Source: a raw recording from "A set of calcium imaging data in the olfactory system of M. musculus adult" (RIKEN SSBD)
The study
In vivo two-photon GCaMP imaging of the adult mouse olfactory system, from sensory neurons and their axon terminals in glomeruli to mitral/tufted cells. It compares activity during nasal airflow with activity during odors at several dilutions.

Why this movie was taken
It is one of many odor recordings, from a tracheotomized mouse under artificial sniffing (one cycle per 0.6 s, inferred). GCaMP3 (brighter when calcium rises) is in mitral/tufted cells; that these are dendrites in glomeruli is inferred. The odor, ethyl hexanoate 1:100, is inferred from the file label. Exposure lasts 12 s; stimulus times are not recorded, and onset at about 55 s (so offset near 67 s) is inferred from signal timing in sampled trials. Both panels show the same 366 x 24 µm strip, 0.66 µm per pixel. Top: fluorescence in gray. Bottom: dF/F against the 48-53 s mean; black no change, red to yellow to white increases, blue to cyan decreases. There are 276 frames, 0.101 s apart, each the mean of 3 scans, covering 48.0-75.8 s of an 81 s recording. Blurring limits fine detail; motion and bleaching are uncorrected, and detector offset is not subtracted. The recording was not chosen for its content and may be uneventful.

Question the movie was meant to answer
Does calcium in mitral/tufted cells change around the odor exposure, and if so where, when and in which direction?

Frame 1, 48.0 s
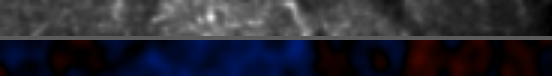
Mitral and tufted cells, the olfactory bulb's output neurons, are at rest before the odor, with their dendrites probably spread through several glomeruli in this strip. In the mouse, sensory neurons expressing the same receptor converge on a glomerulus and release glutamate onto the apical tufts of its mitral and tufted cells. Periglomerular and short-axon cells inhibit those tufts, and granule cells inhibit the lateral dendrites deeper down, so an odor can excite some glomeruli and suppress others. GCaMP3 reports the resulting calcium, which enters mainly through voltage-gated channels and NMDA receptors. It lags spiking by tenths of a second, and it shows inhibition only where resting calcium is high enough to fall.

Tracheotomy separates breathing from nasal airflow, so artificial sniffs set the rhythm of input. Ethyl hexanoate, a fruity ester, should arrive near 55 s.

A densely labelled patch of neuropil, probably one or more glomerular tufts, is bordered by a bright oblique process, probably a dendrite, with dimmer neuropil beyond. The dense patch sits slightly below its own 48–53 s mean and parts of the dimmer neuropil slightly above. Such weak, opposite offsets fit spontaneous or sniff-linked fluctuation, though slight tissue movement could contribute; one frame cannot separate these.

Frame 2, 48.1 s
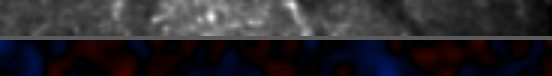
The mitral and tufted cells of the dense tuft regain about 6% of their GCaMP3 signal within 0.1 s and now sit at their mean, about 7 s before the odor is expected. The gain is shared by the whole tuft and no neighbor matches it: the neuropil on the near side does not change, and the neuropil beyond the oblique process slips by about 2%.

Glutamate released onto one glomerulus would lift its tuft together in this way, so a small sniff-driven rise may be starting. The residual patches of either sign within the tuft do not follow dendrites and look like photon noise. One step cannot separate a rise from a chance fluctuation; a shared rhythm near 0.6 s over the coming frames would support sniff-locked input.

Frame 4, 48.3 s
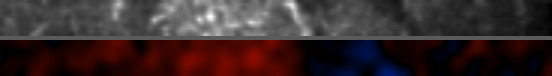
The mitral and tufted dendrites in the dense patch now gain calcium together, well before the odor is expected. GCaMP3 fluorescence rises across nearly the whole patch within 0.2 s, to about 11% above its mean, and is still climbing. The rise stops near the oblique process, beyond which part of the neuropil stays slightly below its mean; weaker increases, about 3 to 4%, reach the neuropil on the patch's other side.

A rise shared across the tuft and bounded this way is what common glutamate input to a glomerulus would produce, so a sniff is a plausible trigger. In other work on mice, airflow itself makes olfactory sensory neurons fire and contributes to basal glomerular activity without odor (PMC13116878). The neuropil beyond may simply receive weaker or differently timed input; its small deficit does not establish inhibition. The initial dip could be the trough of this rhythm. Slight tissue movement remains possible until the rise recurs about every 0.6 s.

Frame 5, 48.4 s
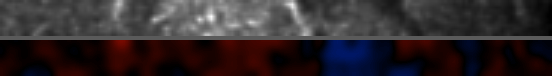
The dense tuft keeps part of its calcium rise but has already lost more than half of it, while the neuropil beyond the oblique process drops further, to about 7% below its own mean. Its deficit now forms a coherent patch about 40 µm wide, reaching closer to the process than before. A brief burst of sniff-driven glutamate release could end this soon, because a small calcium load in thin dendrites is probably buffered and pumped out quickly.

The neuropil's deficit has lasted about 0.3 s and grown while the tuft both rose and fell, so it does not mirror the tuft closely. Its dendrites could belong to another glomerulus with its own ongoing input, or interneurons driven by the active tuft could be inhibiting them with a delay. A slight focal shift could also dim it. Repeated opposition to the tuft at the sniff period would favor phase-shifted activity; drift unrelated to the sniff would favor independent spontaneous activity.

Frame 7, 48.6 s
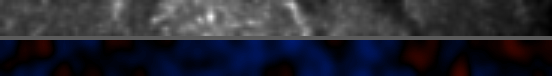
The mitral and tufted dendrites in the dense tuft have lost their brief calcium rise and fallen about 4% below their mean, about 0.6 s after their first dip. Dip, rise and dip over one inferred sniff period is what sniff-timed glutamate release would produce: calcium enters during airflow, then is pumped out and buffered as input wanes. This supports reading the first dip as a trough, but one cycle does not establish a rhythm.

The neuropil beyond the oblique process stays about 5% below its mean, its deficit weaker and broken up, although the tuft has gone from peak to trough. It therefore does not simply oppose the tuft. That weakens the idea that the active tuft was inhibiting it, though delayed inhibition remains possible. The neuropil on the tuft's other side is close to its mean, so the fall belongs mainly to the tuft rather than to the whole field, as a pause in that glomerulus's input would predict.

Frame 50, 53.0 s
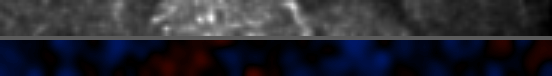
The mitral and tufted cells of the dense tuft have pulsed with almost every inferred sniff for over 4 s, with no sustained calcium change before the expected odor. The tuft's GCaMP3 signal rises and falls as one unit about every 0.6 s, usually by 5 to 10% on either side of its mean. Its latest peak came at about 52.4 s and its latest trough at 52.8 s. Such a regular, tuft-wide rhythm without odor fits glutamate released by airflow at each sniff. The tuft shifts sideways by less than about 0.1 µm with the rhythm, so sideways movement cannot explain it; a rhythmic change of focus is harder to exclude.

The near-side neuropil carries the same rhythm at roughly a quarter of the strength, peaking about 0.1 s after the tuft; one short process there brightened in this order in the last cycle. The neuropil beyond the oblique process does not share it. It wanders slowly instead, from about 7% below its mean near 48.8 s to about 8% above it near 51 s. That argues against inhibition by the tuft or opposite-phase input, and suggests independent spontaneous activity.

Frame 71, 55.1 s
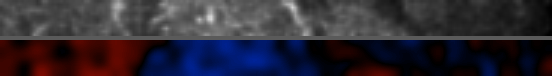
The near-side mitral and tufted cells begin to gain calcium at 55.1 s, while the dense tuft is in an ordinary trough. Up to 55.0 s the near side stayed within its resting range, with only its short oblique process brightening weakly; now the whole territory is about 6% above its mean, more than at any earlier time, and a thin process nearer the tuft is about 12% up. The rise ends sharply at the tuft's edge, as a separate glomerulus would. Odor is expected about now, but a single frame this early does not yet separate an odor response from a strong resting pulse.

The dense tuft has kept its 0.6 s rhythm since 53 s, with further peaks near 53.1, 53.7, 54.3 and 54.9 s. Its present low, about 10% below its mean, is no deeper than earlier troughs and arrives on time, so it is not evidence of odor-evoked inhibition. The steadiness of the rhythm makes sniff-timed glutamate input more likely than chance fluctuation. A near-side rise outlasting the next sniff would favor odor.

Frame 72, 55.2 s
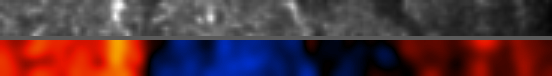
The mitral and tufted dendrites on the near side of the dense tuft are now taking up calcium strongly, probably as the first odor-laden sniff reaches their sensory input. Within 0.1 s GCaMP3 climbs from about 6 to 30% above baseline across the whole ~95 µm of this neuropil, well beyond the earlier resting swings, and to about 55% in the thin process, as expected if that is a dendrite of the same responding cells. A resting sniff pulse can no longer explain this rise, though the next sniff must still show whether it lasts.

The rise still stops abruptly at the dense tuft, which stays below its mean. This fits separate glomeruli with different receptors, and a focal shift would be unlikely to brighten one side so evenly. The tuft's deficit has barely changed and matches its usual trough, although early inhibition through periglomerular and short-axon cells cannot be excluded from one frame. The far neuropil, well beyond the oblique process, also begins a weaker rise of about 12%, perhaps a second, less sensitive or later-driven glomerulus.

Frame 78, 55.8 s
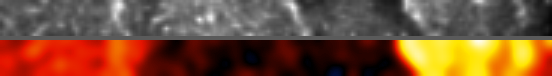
The mitral and tufted dendrites in the far glomerulus, past the neuropil beyond the oblique process, now give the strongest neuropil response in the strip. Their calcium climbs steeply from 55.2 to 55.5 s, holds near 70% until 55.7 s and rises again to about 80%, filling a territory with a sharp slanted border and brightening its edge process in raw fluorescence. It lags the near-side neuropil by 0.1 to 0.2 s but is not less sensitive, as I had suggested: its gain is larger even in raw fluorescence.

The near-side neuropil instead peaks near 55.3 s at about 42%, falls to 18% by 55.7 s, and rises again at 55.8 s, about one sniff after its first rise. That recurrence supports odor input renewed by each sniff. The dense tuft responds too: its upswing at 55.5 s reaches about 27% above its mean, roughly twice any resting peak, before it falls back to about 5%. Its earlier deficit was therefore a rhythmic trough, and odor now adds to its airflow-timed input. The intervening neuropil has gained only about 5%, consistent with glomerulus-specific receptor input.

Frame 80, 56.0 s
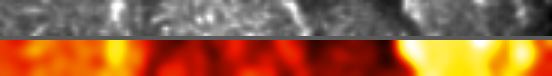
The mitral and tufted dendrites in the near-side neuropil receive their second strong drive of the odor period, and the dense tuft follows about 0.1 s later. Near-side calcium climbs mainly by 55.9 s, most steeply in the thin process, and then slows. The dense tuft and oblique process rise mostly between 55.9 and 56.0 s, to more than 20% above the tuft's mean. The same order held in the previous cycle and reverses the resting one, in which the faint near-side pulse trailed the tuft. Odor has thus probably brought the near-side drive earlier in the sniff. The tuft already exceeds every resting peak, so odor probably strengthens its airflow-timed input.

The far glomerulus also gains, from about 80 to 92%, in step with the near side, so sniff-renewed input rides on calcium left from the first sniff. The neuropil beyond the oblique process climbs from about 5 to 17%, least beside the far glomerulus, which argues against stray light from there. These different gains, confined to their own territories, fit glomerular input better than a focal shift.

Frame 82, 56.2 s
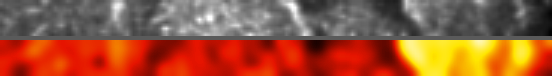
The mitral and tufted cells are passing the peak of this sniff's drive at different times in different glomeruli. Near-side calcium is already falling at 56.1 s, most in the thin process, but stays well above baseline as odor input wanes. The dense tuft keeps rising to about 32% at 56.1 s, 0.6 s after its previous upswing, then slips back. This repeats the near-side-then-tuft order, suggests later glutamate release onto the tuft, and confirms that the tuft's odor-period peaks far exceed its resting ones.

The neuropil beyond the oblique process now rises clearly, to about 26%, and keeps climbing as the tuft recedes. I earlier emphasized how little it responded; its input may instead arrive late or be amplified slowly. The far glomerulus meanwhile falls from about 92 to 74%, so its calcium does follow the sniff and is not simply held up by slow indicator decay. Its fall while its neighbor rises further argues against stray light; it remains the strongest responding neuropil.

Opposite changes in neighboring territories do not suit uniform dimming or a single focal shift, and probably reflect differently timed inputs.

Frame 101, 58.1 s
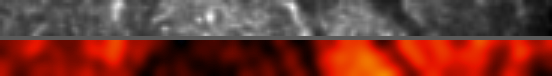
The mitral and tufted cells have redistributed their odor response: the neuropil just beyond the oblique process is now strongly active, while the far glomerulus has lost much of its early calcium. The former climbed over about 1.5 s, reached roughly 50% by 57.6 s and sags to about 43% at 58.1 s, visibly brightening its raw GCaMP3 signal. A dim slanted gap separates it from the far glomerulus, supporting two glomeruli with different receptor input. It stays high while the other regions pass their troughs. Slow recruitment through external tufted cells, rising odor concentration, or release from inhibition could cause such a delay.

The far glomerulus still pulses with each sniff, but its peaks have fallen from about 92% to 77, 67 and 58%, and its troughs to 28%. Receptor adaptation, presynaptic inhibition of sensory terminals, or both could do this. Bleaching or uniform dimming cannot explain opposite changes in neighbors. The near-side cells keep rising to more than 40% at each sniff. The dense tuft peaks about 0.1 s later at 26 to 31% and bottoms at 5 to 10%, so throughout this interval odor has kept it above its resting level, though it is starting to decline.

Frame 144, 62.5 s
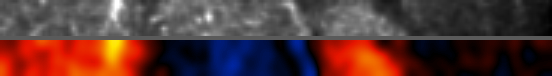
The far glomerulus's mitral and tufted cells have now lost nearly all of their odor response, although odor drive persists nearby. Their sniff peaks have shrunk from 42% at 58.4 s to about 10%, and they return to baseline between them, while near-side peaks stay near 40% and the neuropil beyond the oblique process holds a plateau of 30 to 55% with little sniff rhythm. This selective loss argues against a general fall in odor delivery. Receptor adaptation or presynaptic inhibition remains likely. In anesthetized mice, glomerular habituation after a longer odor exposure was traced to reduced peripheral input (PMC4585128). Persistent firing or slow calcium clearance could sustain the plateau.

The dense tuft has also lost its odor-driven increase: its peaks have declined from 23 to about 8% and its troughs from 5 to -9%, so it again pulses around its resting mean, still about 0.1 s after the near side. That is loss of excitation rather than inhibition below rest. The tissue has shifted by about 1 µm toward the near side since rest, which accounts for the dark border along the oblique process but is too small to produce the whole tuft's decline.

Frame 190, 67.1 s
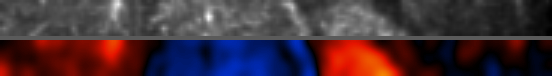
The mitral and tufted cells have held much the same glomerulus-specific response for another 4.6 s, with no clear sign yet that the odor has ended. Near-side cells still gain calcium to 36 to 39% at each sniff, most recently at 66.7–66.8 s, and are down to about 11% at 67.1 s. That equals their lowest earlier odor-period trough and arrives on time, so it looks like ordinary sniff modulation; only the next sniff can show whether odor input is still renewed. The neuropil beyond the oblique process keeps a somewhat lower plateau near 30% and dips when the near-side cells peak; weak phase-shifted input or brief inhibition could explain this. The far glomerulus still makes only small sniff-linked rises, up to about 12%, so its adaptation or suppression persists.

The dense tuft now falls 12 to 14% below its mean at each trough and only about regains it at the peak, near 66.8–66.9 s. Its swing is about as large as at rest but its cycle mean has sunk to roughly 6% below, so airflow-timed input persists on a lower baseline. Lateral inhibition is plausible, but bleaching, focal drift or other slow tissue change could produce the same shift; recovery after odor remains the key test.

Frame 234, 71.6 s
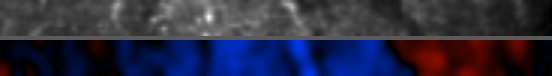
The mitral and tufted cells lose their odor responses one glomerulus at a time, as expected once odor ends near 67 s. Near-side cells miss their next sniff rise and reach baseline by about 67.4 s. The neuropil beyond the oblique process outlasts them: its calcium holds at 25 to 40% for more than a second, drops to about 17% between 68.4 and 68.7 s, and reaches its mean only at about 70 s before settling some 12% below. Its plateau thus did not need odor renewed by each sniff; lingering odorant, self-sustained firing or slow calcium clearance could carry it, and after-inhibition or a drifting baseline could follow.

The far glomerulus first falls about 6% below baseline, from 67.4 to 68.7 s, while its neighbor is still active, and then climbs to about 8% above as that neighbor fades. Inhibition from the active neighbor, followed by its release, would fit this order, but focal drift is not excluded.

The dense tuft keeps its sniff rhythm. Its peaks still reach its mean until 68.6 s, then sink to about 12% below it by 71 s. A deficit that deepens after the odor argues against inhibition needing ongoing odor. Near-side cells back at baseline and the far rise argue against uniform bleaching.

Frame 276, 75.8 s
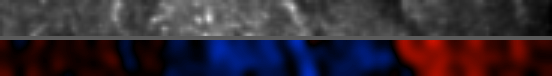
The mitral and tufted cells have settled into weak, sniff-period activity, about 9 s after the inferred odor offset. Near-side calcium stays within a few percent of baseline. Its faint pulse again peaks about 0.1 s after the tuft's, as it did before the odor, so its lead during odor probably depended on odor-driven input.

The dense tuft still pulses with each sniff, between roughly 20% below its mean and 6 to 10% below it, a somewhat smaller swing than at rest. Its average deficit has eased by only about 3 percentage points since 71.6 s, so airflow-timed input continues on a lowered baseline. The near side has returned to its own baseline, so uniform bleaching does not explain this; lasting suppression, bleaching confined to the brighter tuft, or focal drift might. The neuropil beyond the oblique process also remains about 10% below its mean.

The far glomerulus keeps a modest rise, about 8 to 10% on average up to the same border, with no clear further trend. Such persistence argues against a brief off-response; prolonged disinhibition or focal drift remains plausible.

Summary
Mitral and tufted cells receive glutamate from sensory neurons in glomeruli, and GCaMP3 reports the resulting dendritic calcium. Before odor, the dense tuft pulsed about every 0.6 s, usually by 5 to 10% around its mean, as airflow-driven input would predict; sideways movement was too small to explain this. From 55.1–55.2 s the regions, probably separate glomeruli, diverged. Near-side dendrites rose to about 40% or more at each sniff until about 67 s, with little decline. The far glomerulus climbed to about 90% by 56.0 s, then lost most of its response by 62 s. The dense tuft's peaks rose to about 30% from the first sniffs, and its cycle mean sank back to rest by about 62 s and below it later. The neuropil beyond the oblique process built up over about 2 s, held a plateau, and outlasted the near side by more than a second, reaching its mean only near 70 s. The far glomerulus dipped briefly after odor and then held a modest rise, while the tuft stayed low.

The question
Yes, calcium changes around the odor period. Increases are clear in all four regions: near side from 55.1–55.2 s, far glomerulus within another 0.1 to 0.2 s, dense tuft by 55.5 s, middle neuropil above 25% by 56.3 s and about 50% by 57.6 s. Near-side responses last about 12 s, matching the exposure, but because onset was itself inferred from such signals, they cannot independently confirm odor timing. Three other recordings of this field with the same odor repeat these time courses, including the small decreases: far glomerulus about 5 to 7% below baseline just after odor, middle neuropil and dense tuft about 10 to 15% below afterwards. The decreases are reproducible in the signal, but their cause is not settled. The tuft's deficit deepens after odor, which argues against inhibition needing ongoing odor, and it largely recovers before other recordings, which argues against permanent bleaching. A slow shift of about 1.3 µm, also repeated, leaves focal change possible. Without a blank recording, odor and time under the laser cannot be fully separated.

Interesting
1. Neighboring glomeruli follow different time courses: repeated, transient, declining and delayed-sustained. Receptor affinity, adaptation, presynaptic inhibition or external tufted-cell recruitment could set these. I am confident of the difference, unsure of the cause. Image sensory terminals and mitral/tufted dendrites together across dilutions, then block GABA-B receptors.

2. Odor changes timing as well as size. The near side's faint resting pulse trails the tuft by about 0.1 s, leads it by about 0.1 s during odor, and trails again afterwards; the tuft's own timing hardly moves. The same happens in the other three recordings. Odor input arriving earlier in the sniff than airflow-driven input would do this; in other work, mitral and tufted cells lock to the sniff at different times even without odor (PMC7378796). Vary sniff rate and dilution, use a faster indicator and record spikes.

3. The middle plateau outlasts odor while the far glomerulus is depressed, and the far glomerulus rises as that plateau ends. Lateral inhibition and its release could link them, but the relation is only in time. Confidence in the sequence is high, in the mechanism low. Repeat with blank trials, a calcium-independent red reference and z-stacks; if the changes survive, silence the middle glomerulus's input or block GABA-A receptors locally.

